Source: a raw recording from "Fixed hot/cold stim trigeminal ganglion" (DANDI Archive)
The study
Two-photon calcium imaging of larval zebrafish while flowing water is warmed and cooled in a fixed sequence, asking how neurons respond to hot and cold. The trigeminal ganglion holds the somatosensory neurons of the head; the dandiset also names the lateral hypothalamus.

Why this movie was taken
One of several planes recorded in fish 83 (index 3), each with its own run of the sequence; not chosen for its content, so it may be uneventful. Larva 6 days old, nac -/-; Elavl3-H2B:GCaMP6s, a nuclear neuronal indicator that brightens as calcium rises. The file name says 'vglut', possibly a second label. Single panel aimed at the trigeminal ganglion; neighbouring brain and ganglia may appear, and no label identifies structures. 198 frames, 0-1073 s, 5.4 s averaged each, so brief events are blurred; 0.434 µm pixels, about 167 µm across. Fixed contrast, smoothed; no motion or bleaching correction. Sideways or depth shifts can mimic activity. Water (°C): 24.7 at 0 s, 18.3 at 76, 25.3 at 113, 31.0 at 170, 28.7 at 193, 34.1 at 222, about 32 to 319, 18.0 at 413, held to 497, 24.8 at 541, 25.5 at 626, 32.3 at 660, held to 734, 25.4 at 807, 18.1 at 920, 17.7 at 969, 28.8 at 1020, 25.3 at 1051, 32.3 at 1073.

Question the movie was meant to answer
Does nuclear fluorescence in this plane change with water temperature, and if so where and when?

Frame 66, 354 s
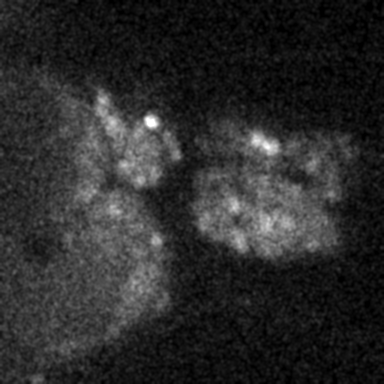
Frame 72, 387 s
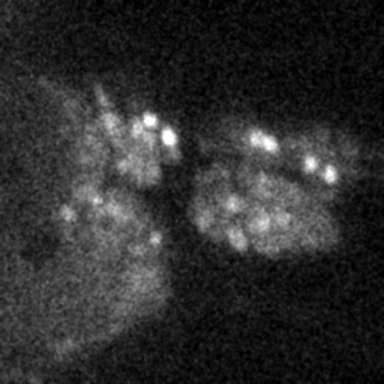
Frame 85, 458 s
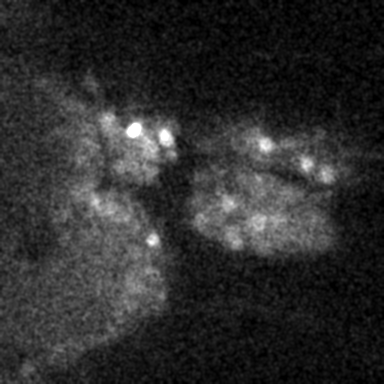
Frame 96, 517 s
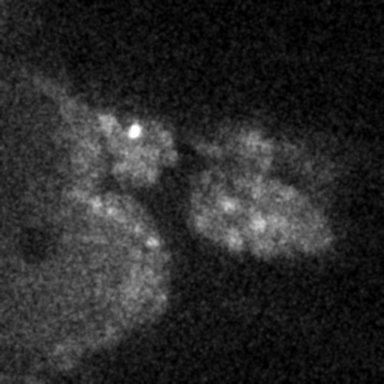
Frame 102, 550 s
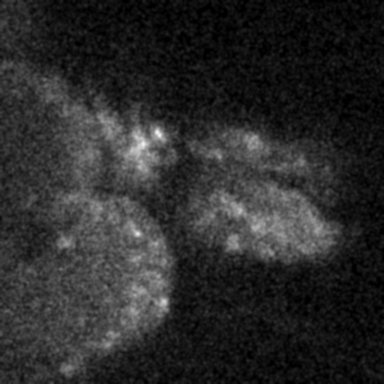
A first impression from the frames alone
A neuron falls silent when cooling pauses at 25 °C and fires again when cooling resumes. Seen: the nucleus is strong during cooling (773-806 s), indistinct while the water drifts only from 25.4 to about 24 °C (844-877 s), back from 888 s and bright at 899-915 s, then faded by 937 s in steady cold. The ganglion's pattern is stable through this, so the pause separates rate from absolute temperature. Unexplained: it begins weakly in steady warmth in both cycles. It also showed no clear response in the first cooling (25 to 18 °C), although it did respond over nearly the same range at 888-915 s. Inference: it codes falling temperature, with sensitivity set by rate or by earlier heat.

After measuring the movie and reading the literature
Nerve cells fire while water cools, then stop
In a larval fish's head, a nerve cell lights up while the water is getting colder and goes dark when the cooling pauses or ends, and in two separate runs it barely reacted to the first cooling of the run, for a reason this experiment cannot settle.

The test that would decide the first reader's 'earlier heat' cannot be run here: every recording presents the same sequence, so warmth and order are confounded. When I compared them, heat history and a plain order step fitted almost equally (0.80 against 0.78 in this plane, 0.75 against 0.73 in plane 2). What follows is what remains.

A nucleus at the rim of a cell cluster beside the hindbrain, presumably trigeminal (inferred; nothing labels it), is bright while water cools from 30 to 25 °C, falls to base while it drifts slowly near 24 °C, returns when cooling resumes, and fades in the 18 °C hold. It is strong in 3 of 3 later testable cooling ramps and near base in the one pause and both cold holds. Half-times trail the temperature corners by about 15-30 s, plausible for a nuclear indicator averaged over 5.4 s.

Sideways or depth movement does not explain this from 770 to 969 s. Shift is small, inactive tissue is steady, and texture matches between epochs as well as between halves of one epoch. The adjacent plane, recorded in its own run, shows the same nucleus in the same order. Averaging 13 raw frames only blurs timing. Display clipping hides the true height of the bright plateau, but cannot create the dark pause between two bright periods.

Falling temperature, rather than cold itself, is therefore the drive. Whether the cell reads the rate or the difference from a slowly adapting reference is open. Stated criteria find 11 phasic peaks in 5 of 6 movies, at most 8 distinct cells, including 2 in fish 47 and 1 in fish 60; plane 0 has none.

The weak first response is also seen: rises of 0.11 and 0.75 here, 0.15 and 0.60 in plane 2, to ramps of nearly equal range and rate at matching depth. Ten of the 11 phasic peaks share it, but they were selected partly for a strong later response, and the fish 60 cell answers both ramps equally. Across all cooling-responsive peaks there is no consistent direction: plane 2 favours the later ramp 15 to 0, plane 0 the first 18 to 3. Two other cells in this fish answer both ramps alike, so the first stimulus was effective.

Against a pure rate code, the cell glows weakly in both warm holds; depth changes modestly in the second, and the cause is open. The last short cooling gave no response, but focus was lost.

Cold receptors that fire during cooling and adapt are long known in mammals, and a model ties this to TRPM8 desensitisation (PMC4591370). I found no paper with this cell in larval zebrafish, but the source study's own paper was not available. This is a known response type in a new place, with an unexplained weak first response.

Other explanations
1. Movement in depth or sideways removes the cell at 844-877 s. Shift is under 1 px there, texture stays at the ceiling, and the cell dims and returns in two adjacent planes. About 0.03.
2. A cool temperature window rather than rate. The target is silent at 24 °C in the pause yet full at 18-22 °C in cooling; R² 0.44 and 0.40. Against my reading: the second nucleus in the main plane fits a window (0.62) better than rate alone (0.31) and as well as rate with history. About 0.05 for the target.
3. Difference from a slowly adapting reference temperature. R² 0.45 and 0.60 for the target, close to rate alone. Rate and this cannot be separated here, and both are 'falling temperature' codes. About 0.3 as the mechanism.
4. The weak first response is an order effect (start of scanning, flow or settling) rather than heat. Fits almost as well as heat history, and every run has the same order. About 0.4.
5. Part of the first-ramp difference is local depth change too small for the texture measure. About 0.15.
6. Another ganglion or a post-synaptic cell. No label identifies the structure. About 0.2.
7. Bleed-through from the neighbour at (136,131). It stays bright in cold holds when the target is dark. Rejected, except for the 76 s bump.

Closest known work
Nearest opened: PMC4591370 (passages read), a model of mouse corneal cold thermoreceptors. Same: firing rises while temperature falls and then adapts, with hysteresis, attributed to TRPM8 desensitisation. Differs: mammalian nerve endings that often fire at rest in the warm. What is left as new: such a profile in nuclei of the larval zebrafish head, and a weak response to the first of two matched ramps, cause unknown.
PMC5492152 (passages read): mouse skin cold fibres with adapting and sustained responses; colder range, no pause test.
PMC9946826 (abstract opening only): mouse cortical neurons responding to cooling or warming.
PMC12222022 (abstract opening only): mouse trigeminal heat coding.
PMC10624821 (abstract opening only): fly second-order neurons tracking temperature change in either direction.
From memory, leads only: heat-evoked swimming in larval zebrafish with trigeminal imaging, and mouse spinal coding of temperature change. The two ids guessed for these were not in the collection.

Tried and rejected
Heat history as the established cause: withdrawn after an order step fitted nearly as well.
A general rise in cooling responses during a run: rejected. Of all cooling-responsive peaks, those more than twice as strong in the later ramp versus the first number 9 versus 8 (main), 15 versus 0 (plane 2), 14 versus 1 (plane 1), 3 versus 18 (plane 0), 5 versus 14 (fish 60) and 4 versus 5 (fish 47). Some of these are depth effects or cells of other kinds.
At the second nucleus's place plane 0 shows the reverse (rise 0.20 first, 0.05 later), although there is no clear phasic cell there.
The tracked-peak trace jumped to neighbours when the nucleus was dark; fixed discs were used instead.
The covarying streak at upper left (r = 0.87) looked like shared depth drift until plane 2 resolved it into nuclei.
A role-reversed search gave 0-1 peaks per movie against 2-11 for the phasic profile, many of the latter weak.
The fish 47 half-off2 of 473 s in a check is a script error from clipped maxima.

